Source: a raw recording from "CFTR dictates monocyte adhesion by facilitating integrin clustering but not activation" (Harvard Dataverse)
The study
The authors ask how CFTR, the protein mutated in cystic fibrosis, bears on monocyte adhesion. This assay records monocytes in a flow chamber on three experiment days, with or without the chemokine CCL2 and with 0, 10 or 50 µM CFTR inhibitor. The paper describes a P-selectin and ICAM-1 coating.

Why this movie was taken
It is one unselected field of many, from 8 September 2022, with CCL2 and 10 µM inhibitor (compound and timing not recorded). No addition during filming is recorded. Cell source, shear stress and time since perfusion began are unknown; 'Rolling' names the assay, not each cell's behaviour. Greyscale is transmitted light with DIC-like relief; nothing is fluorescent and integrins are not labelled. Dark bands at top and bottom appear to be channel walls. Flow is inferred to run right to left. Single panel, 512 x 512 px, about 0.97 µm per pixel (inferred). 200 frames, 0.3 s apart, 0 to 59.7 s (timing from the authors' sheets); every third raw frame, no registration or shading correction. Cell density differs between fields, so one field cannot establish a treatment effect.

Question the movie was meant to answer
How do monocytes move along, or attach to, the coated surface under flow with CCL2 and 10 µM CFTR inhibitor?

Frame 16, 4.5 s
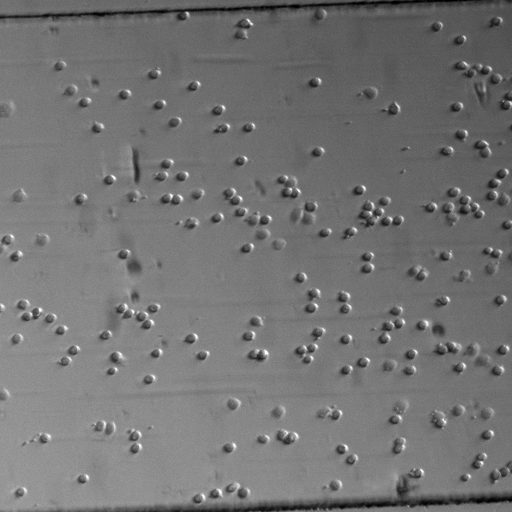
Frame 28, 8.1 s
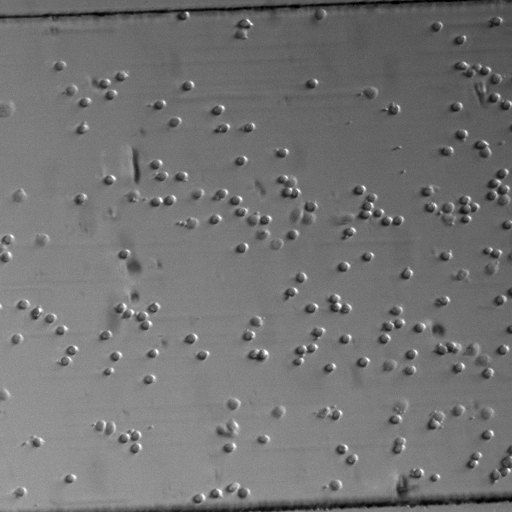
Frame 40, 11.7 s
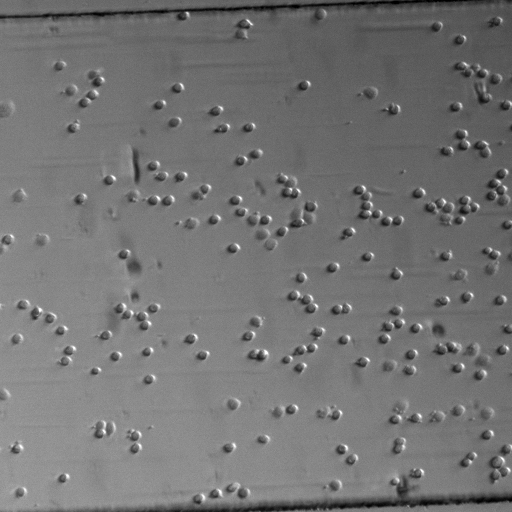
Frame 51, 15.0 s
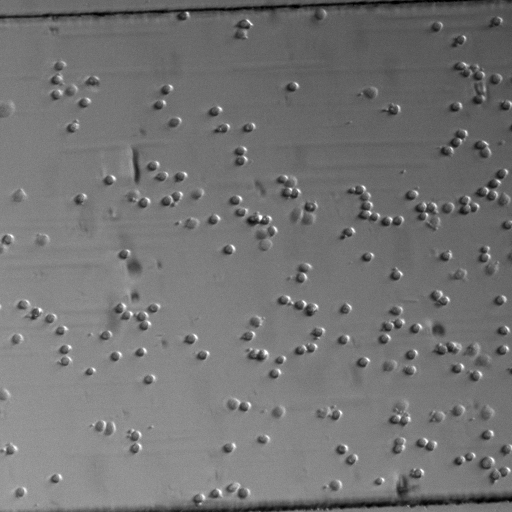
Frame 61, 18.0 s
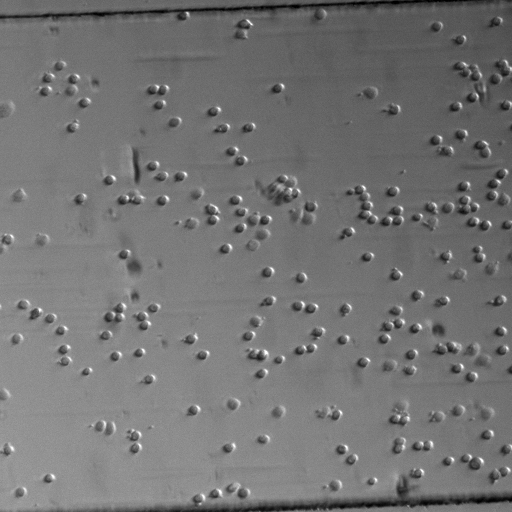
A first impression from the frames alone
A monocyte loses its rolling partner, brakes and then holds alone for about 50 s, later becoming a capture site. Seen: the cell is in a pair at 4.5 s and single by 5.1 s. It travels about 25 µm more by 10.2 s (roughly 4 µm/s), then shifts by no more than about 2 µm to 59.7 s. No cell touches it until a pale traveller arrives at about 45.9 s, and by 56 to 59.7 s compact newcomers also lie beside it. Established knowledge: rolling followed by sustained arrest is what chemokine-triggered β2 integrin binding to ICAM-1 produces. Inference: because there was no neighbour for about 35 s, obstruction or flow shelter cannot explain this stop. It is one of the cleanest arrest candidates in the field and shows how an arrested cell can seed a group. Dense selectin bonding remains possible.

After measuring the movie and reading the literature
A rolling monocyte stops alone and stays put
A slowly rolling white blood cell lost its partner, hopped about 21 micrometres further, then stopped abruptly with no other cell near it and stayed almost still for the last 50 seconds of the film; what held it there was not tested.

What was not tested comes first. No integrin block, EDTA, shear step or uninhibited CCL2 field was available, so the molecule holding this cell is inferred, and the effect of the inhibitor cannot be addressed.

The event itself is clear, in one cell. Two monocytes drift together at about 1.3 px/s, speed up over frames 14-17, and one is gone by 5.1 s. The other hops 22 px (about 21 µm) in bursts and stops within about two frames by 9.9 s. It stays within about 1.5 px until 53.7 s and is still there at the end. It is not perfectly rigid: it creeps 1.3 px downstream, more than 93% of 104 held cells.

The reader was right that nothing blocked it: the nearest detected compact cell was about 34 px away, and other cells kept moving. The reader missed a small particle that comes loose upstream at frame 14, streaks beside the pair at 15, and apparently rides as a bump on the survivor from 17. Cause is unproven: the pair was already accelerating, and only 2 of 7 validated isolated arrests in this movie carry a clear bump. "Capture site" is overstated: of two compact newcomers that touched, one left within about two seconds and the other arrived too late to judge.

Does CCL2 explain it? Of 43 automatic arrest candidates in six movies, 36 passed an appearance check. CCL2 plus 10 µM fields gave 28 in 3,113 s of rolling exposure; two no-CCL2 rolling fields gave 1 in 12,050 s. That favours the reader. But the no-CCL2 adherence field gave 7 in 399 s, nearly this movie's rate (12 in 623 s), and one CCL2 field gave none. Counting fields, arrests occurred in 2 of 3 with CCL2 and 2 of 3 without. Isolated arrests come mostly from the main movie (7 of 10). Shear and perfusion time are unknown. The arrest is therefore compatible with chemokine-triggered integrin adhesion, not evidence for it.

Every-third-frame sampling limits the timing of the contact and makes step speeds lower bounds; it cannot create a 50 s hold. The film's end makes 50 s a minimum.

Rolling then arrest is textbook. The nearest paper opened, PMC5013657, shows it in neutrophils on P-selectin, ICAM-1 and IL-8 and no arrest without chemokine; neutrophils also adhere on P-selectin alone (PMC5291781, PMC9692129). The source paper was unreadable; its abstract is at group level.

Verdict: a real, ordinary event with one overlooked particle contact; low interest.

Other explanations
1. Arrest without CCL2, such as selectin-triggered integrin activation, or an effect of time or flow setting (about 20%, counted within the 65% integrin-type total). For: the no-CCL2 adherence field, 7 validated stops. Against: 0 and 1 in the two no-CCL2 rolling fields.
2. Hold by dense P-selectin/PSGL-1 bonds or tethers (about 20%). For: stepwise rolling and slight downstream creep. Against: rare in two no-CCL2 rolling fields on what is described as the same coating. Not tested.
3. Attached particle anchors or primes the cell (about 7%). For: contact about 5 s before the stop. Against: it rolled about 21 µm with the bump aboard; a clear bump is seen on 2 of 7 validated isolated arrests in this movie, absent on most of the others. Bump frequency in still-rolling cells was not counted.
4. Invisible sticky patch or coating defect (about 8%). Nothing seen before arrival, but a molecular patch cannot be excluded.
5. Obstruction, shelter or flow pause: main cause excluded by 34 px spacing and continuing movers.

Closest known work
PMC5013657 (opened, passages) is nearest: human neutrophils on P-selectin/ICAM-1/IL-8 roll at about 1 µm/s and arrest, but do not arrest on P-selectin/ICAM-1 alone. Same kind of event; differs in cell type, chemokine, inhibitor and its integrin reporters. What is left as new: nothing general, only one more example in a monocyte with CCL2 and inhibitor, and an anecdotal particle contact.
PMC9692129 (opened, passages): neutrophils firmly adhere on P-selectin, which activates β2 integrin without chemokine and faster with ICAM-1; supports rivals 1 and 2.
PMC5291781 (opened, passages): neutrophils firmly adhered on P-selectin without chemokine.
PMC3656870 (opened, passages): THP-1 arrest with MCP-1/CCL2 through α4β1/VCAM-1 tethers by AFM.
PMC13685610 (opened, passages): later paper by the same group on integrin clustering; summarises the CFTR result.
PMC4928115 (abstract only): microjumps on tether breakage, resembling the stepwise motion.

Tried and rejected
Data handling: averaging cannot have made the event (single unregistered frames; no duplicates, drift at most about 0.35 px). Keeping every third raw frame can hide sub-0.3 s steps and the exact particle contact, so step speeds are lower bounds and contact order is limited to one frame; a 60 s excerpt censors the hold, so 50 s is a minimum.
Validation: of 43 automatic arrest candidates, 36 passed appearance checks (stop site different before, stable after); 7 failed, including both in other3 and the only one in other6. One candidate that failed, (96,314), has close neighbours. My earlier unvalidated counts (34 v 2 and 9 v 1) are replaced by 28 v 1 and 8 v 1 for the CCL2 and no-CCL2 rolling fields. Validation removed candidates only; missed events were not counted.
Sensitivity: with 10 s holds and 12 px rolling, unvalidated rates stay overlapping by field: 3.0-33.7 per 1000 s with CCL2; 0.33, 1.19 and 35.1 without.
Detector positive control: it finds the focal stop (frame 32). Its 28.5 s hold is a threshold effect; direct tracking shows the hold to the end.
Rejected readings: flow pause. Site-texture percentile (86th) uninformative because reference patches were not strictly cell-free and the average included the arriving cell. Bump angle unreliable after frame 60.

